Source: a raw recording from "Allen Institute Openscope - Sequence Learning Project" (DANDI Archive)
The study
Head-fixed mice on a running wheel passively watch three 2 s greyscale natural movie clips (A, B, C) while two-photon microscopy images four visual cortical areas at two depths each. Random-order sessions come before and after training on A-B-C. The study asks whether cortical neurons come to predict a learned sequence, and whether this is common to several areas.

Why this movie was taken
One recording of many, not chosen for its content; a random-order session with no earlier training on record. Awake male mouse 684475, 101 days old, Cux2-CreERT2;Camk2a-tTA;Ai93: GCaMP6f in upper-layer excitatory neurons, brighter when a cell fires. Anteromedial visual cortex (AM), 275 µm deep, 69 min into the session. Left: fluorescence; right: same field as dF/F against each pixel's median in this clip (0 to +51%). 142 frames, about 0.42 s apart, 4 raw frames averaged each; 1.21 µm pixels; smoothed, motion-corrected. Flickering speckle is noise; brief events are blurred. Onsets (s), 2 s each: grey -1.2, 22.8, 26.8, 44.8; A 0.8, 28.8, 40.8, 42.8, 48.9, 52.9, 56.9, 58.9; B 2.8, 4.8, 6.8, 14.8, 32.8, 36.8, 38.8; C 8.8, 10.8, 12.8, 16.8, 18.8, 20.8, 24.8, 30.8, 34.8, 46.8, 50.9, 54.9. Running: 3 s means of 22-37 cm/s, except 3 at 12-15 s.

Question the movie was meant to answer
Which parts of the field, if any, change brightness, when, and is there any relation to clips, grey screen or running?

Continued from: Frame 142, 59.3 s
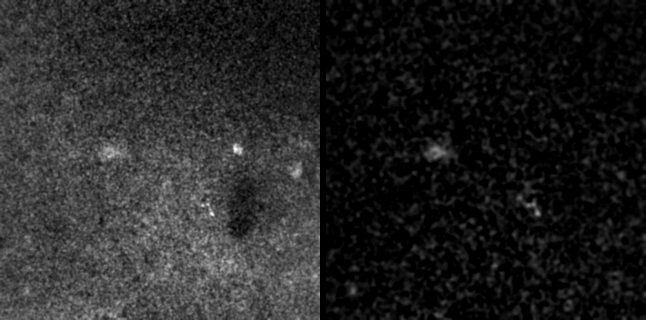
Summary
Excitatory neurons in AM fire sparsely: a few at a time burst, calcium enters during spikes and brightens GCaMP6f, and pumps and exchangers probably clear it over one to several seconds. Neurons at one margin burst at 5.5-5.9 s, calcium filling nearby processes and dendrites.

Two neurons gave the largest signals. The vessel-end neuron was already bursting at 0.0 s and saturated again by 31.9, 47.9 and 52.1 s, with fine branches visible in some bursts and smaller rises at 10.1 and 36.1 s. The arbor neuron fired at 8.4, 16.8 and 54.2 s, and weakly at 44.6 s. Each time its dendrites brightened first or brightest, then faded while its soma stayed bright; back-propagating spikes followed by faster dendritic clearance would explain this. Its later somatic tails lasted several seconds.

Other cells gave briefer signals, many of them repeatedly in the same clip. The noted cells were nearly silent only around 24.0-25.2 s. Firing never spread across the whole field. The diffuse background rose by roughly 10-14% above the display floor at 5.5, 17.7 and 47.9 s; the vessel shadow rose too, so scattered light may contribute. Focus and position were largely stable.

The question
Yes, in part. Scattered somata and dendrites change, and several follow particular clips. One soma near the arbor rose in all twelve Cs, peaking 0.8-1.1 s after onset (9.7, 25.6, 47.9 s), and only occasionally in B. The vessel-end neuron's compact neighbour rose in ten of twelve Cs, usually peaking 1.1-1.6 s in (12.2, 22.3, 36.1 s), and rarely elsewhere. A lower-margin soma rose in all seven complete As, some weakly (2.5, 29.4, 58.0 s). Shuffling the clip labels almost never reproduces these three patterns. A distant soma fired in four of seven Bs and no other clip (7.6, 33.6, 37.4, 39.5 s), a weaker case. The vessel-end neuron's five in-clip rises all fell in C, but seven Cs failed. Four days later, a soma near the matching place of the first cell fired in three of six Cs, which supports that preference. The cells were picked from this same minute, so held-out trials are needed. The arbor neuron follows no clip: late B, a B-to-C change and late A twice. Grey started only weak flickers (27.3, 28.2 s). Running was fast through both firing and quiet, and some cells fired in the one slow bin, so speed alone does not explain the activity.

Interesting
1. Two C-preferring cells peak at different delays, about 1.0 and 1.4 s. They probably follow different moments of the clip, as expected if each responds to a local feature; this is a guess until the clip's frames are compared with their receptive fields. Because no A-B-C training is on record, such locking is a sensory baseline, not evidence of learned prediction.

2. The arbor neuron's dendrites led or outshone its soma in four events. In layer 5 neurons of V1, somatic calcium signals also rise and decay more slowly than dendritic ones (PMC6974354), so this need not mean local dendritic spikes came first. I am confident of the order, but not of the mechanism. Fast volumetric imaging with somatic recording would separate these.

3. The vessel-end neuron has an unusually bright resting soma and bursts repeatedly, mostly with its neighbour in late C. The neighbour also fires alone at the same spot (12.2, 22.3 s), so they are separate cells, perhaps with shared input. The bright soma could mean high sensor expression, raised resting calcium or poor health; its return to baseline argues against an unresponsive cell. A structural marker, a check for nuclear filling and neuropil-corrected traces across many trials would help.

